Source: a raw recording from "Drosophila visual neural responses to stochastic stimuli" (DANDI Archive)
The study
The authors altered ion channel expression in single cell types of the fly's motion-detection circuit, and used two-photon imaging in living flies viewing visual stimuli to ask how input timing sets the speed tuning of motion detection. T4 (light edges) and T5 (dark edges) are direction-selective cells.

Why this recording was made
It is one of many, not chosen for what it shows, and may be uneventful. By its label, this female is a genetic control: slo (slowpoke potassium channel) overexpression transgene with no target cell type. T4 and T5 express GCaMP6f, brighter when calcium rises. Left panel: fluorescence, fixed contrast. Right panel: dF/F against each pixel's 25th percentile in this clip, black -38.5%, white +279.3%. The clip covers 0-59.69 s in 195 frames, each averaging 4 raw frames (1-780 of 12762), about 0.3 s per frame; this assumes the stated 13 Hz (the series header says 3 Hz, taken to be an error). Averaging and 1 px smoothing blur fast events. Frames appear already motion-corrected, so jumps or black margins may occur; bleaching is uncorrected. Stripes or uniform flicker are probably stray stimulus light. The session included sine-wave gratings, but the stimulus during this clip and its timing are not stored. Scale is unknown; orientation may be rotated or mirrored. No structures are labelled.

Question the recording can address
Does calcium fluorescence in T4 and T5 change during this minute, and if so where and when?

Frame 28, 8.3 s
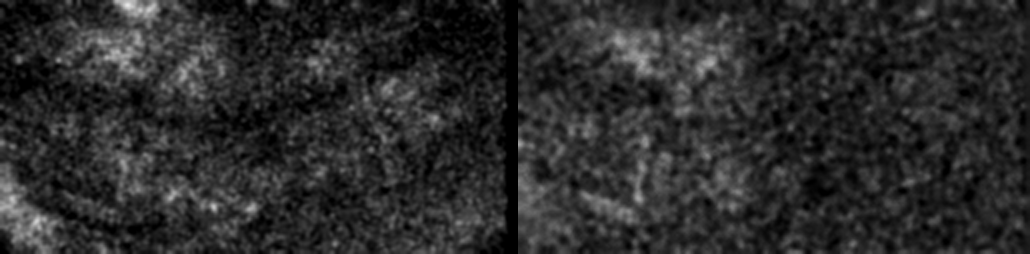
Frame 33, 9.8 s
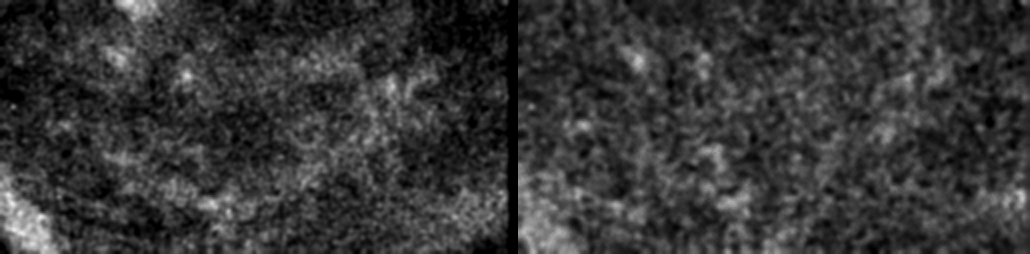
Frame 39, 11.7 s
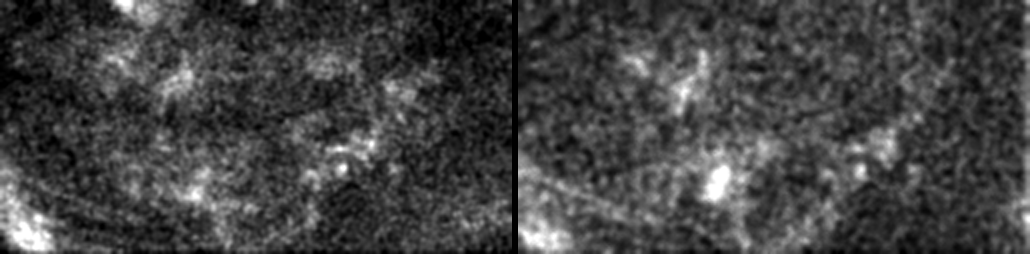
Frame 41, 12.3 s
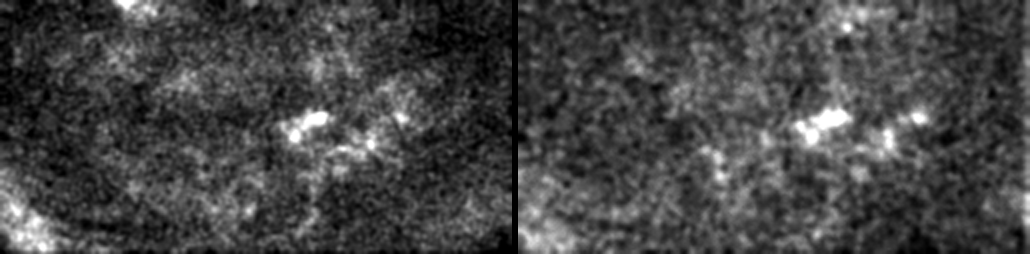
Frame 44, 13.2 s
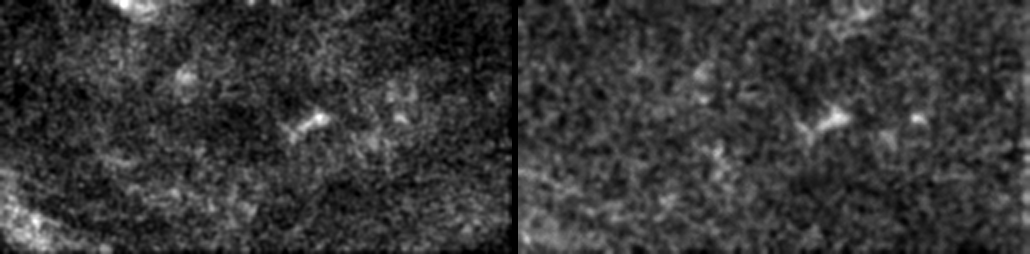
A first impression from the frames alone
Latencies of the opposite sweeps add up to nearly the same total at each site, including the far-margin process. Using noted peak times after the onsets at 8.0 and 32.6 s, the side patch peaks at about 2.8 and 2.8 s, the outer upper group at 3.1 and 2.5 s, the inner upper group at 3.7 and 2.2 s, and the far-margin process at about 5.8 and 0 s. Each pair sums to about 5.6-5.9 s, within about one frame. One edge crossing the same stretch of visual field at constant speed from opposite sides would require this. It would make the far-margin flash at 32.6 s the start of the outward sweep rather than part of the onset response or a focus change. It also predicts an inward third sweep, because the far-margin process was not seen to flash at 56.9 s and the side patch fires about 2.5 s after that onset. The sums are my arithmetic on noted times; the edge is inferred.

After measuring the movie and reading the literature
Opposite visual sweeps mirror activation order in fly neurons
In this fly two bursts of activity visited many of the same places in roughly reverse order, as expected if a bright edge crossed the screen one way and later came back, although the total delay was not equal everywhere and not every other fly showed it.

T4 and T5 neurons map the visual field, so an edge crossing the screen should light their branches in sequence and a returning edge should light them in reverse. At equal speed each site's two delays should add to one total. The first reader saw that at four sites.

What counts against it comes first. No stimulus log exists, so edge, direction and speed stay inferred. The total is not equal everywhere: 8 of 11 sites agree within a frame, the rest run down to 4.63 s, and 22% of four-site choices would look as tight. This fly's block slope is undetermined.

The quoted numbers are right: sums of 5.55, 5.56, 5.86 and 5.87 s. The order reversal also holds over the whole tissue: delays are anticorrelated across sites (r -0.88), and frame patterns match along a constant-sum line, p = 0.045 under a null that respects slow signals.

Among five other movies, three show reversal: two by that test (p = 0.048, 0.033) and one by block fit (slope -1.03, sum 6.30 s, sd 0.12 s; its frame test is p = 0.065). The Mi1-slo fly is undecided and one control, rec_15983103, prefers the same order. Two of the three reversing flies have slopes that exclude -1. Dark-phase responses tend to follow the order of the bright sweep before them, in 4 of 6 and 5 of 6 movies by sign, which is what paired light and dark edges in one direction would give.

The far-margin process lights only in frames 45-50 and 107-108 of the clip, late in sweep one and at the onset of sweep two, and not at the other two onsets. That favours the start of a return sweep over an onset response, though its lit shape differs somewhat. The predicted inward third sweep is unresolved: two sites fit, several fire too early, and the clip ends 2.8 s in.

Could processing have produced it? Averaging four raw frames sets a 0.31 s step, so agreement within one frame is at the resolution limit; smoothing and baseline choice cannot reverse an order. Jitter is small. Each direction was seen once, and the excerpt cuts the third sweep. A single plane cannot separate cell types within a block, so reversal within one cell is untested.

The source paper could not be opened. PMC13211874 states that T4/T5 recordings began with edges in four directions for region selection. The likeliest account is a routine identification stimulus read out through retinotopy: ordinary.

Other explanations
1. Onset response or focus change explains the 32.6 s margin flash (about 15%). For: coincides with the global rise within a frame. Against: absent at the 8.0 and 56.9 s onsets; frame shift about 1 display px. Axial focus was not measured directly.
2. Different neighbouring processes flash in the two episodes (about 25%, compatible with the main reading). For: two parallel lines against one branched line. Against: map r 0.60, at the maximum of its null.
3. The second sweep is oblique or orthogonal, not opposite (about 12%). For: loose slope here, slopes shallower than -1 in three movies, same-order match in rec_15983103. Against: rec_15982680.
4. The close sums come from picking four sites (largely true for 'each site'). For: 22% of four-site subsets are as tight. Against: the order reversal appears in all-tissue tests.
5. Spontaneous waves (about 1%). Against: onset times shared across flies.
6. The third sweep is inward, as predicted (undecided, about 35%). For: side patch 2.48 s then outer upper rising at 2.79 s, against 2.77 and 3.08 s. Against: upper and band sites at 0.64-1.56 s instead of 4.0-4.3 s; best pattern match is sweep 2 (0.55) over sweep 1 (0.42). The clip ends too early.

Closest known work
Nearest opened: PMC13211874. T4/T5 calcium imaging always began with full-contrast ON and OFF edges moving in four directions at 20 deg/s for ROI selection, and pixels were clustered by location and timing of the preferred-direction response. Same: edge probe at the start, response timing used as position. Different: another laboratory; no opposite-sweep latency sum in the passages read. What is left as new is only the arithmetic check in these recordings, not a biological result.
PMC5047565 (keyword passages only): T4/T5 preference and selectivity may conform to a retinotopic organization; no latency sum seen.
PMC8371135 (keyword passage only): nothing relevant returned.
PMC5582866 (abstract only): four cardinal subtypes, ON for T4 and OFF for T5.
Using opposite stimulus directions to cancel response delay in retinotopic mapping is general knowledge; my search returned no fly paper doing it.

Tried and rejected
FFT registration failed on a library argument; replaced by correlation search. Dark corners as a stray-light clock for edge crossing: dropped, mixed with tissue signal and motion. Unfiltered block fits gave no negative slope in rec_15982160 (-0.04) or rec_15983103 (0.06). Restricting to later peaks was chosen after seeing those data and gave rec_15982160 -0.62 but left rec_15983103 with 2 blocks. My first frame-shuffle null broke temporal autocorrelation and was too lenient: 4 of 5 other movies passed it, 2 of 5 pass the stricter one. Third episode as a plain repeat of sweep 1 or 2: not supported.

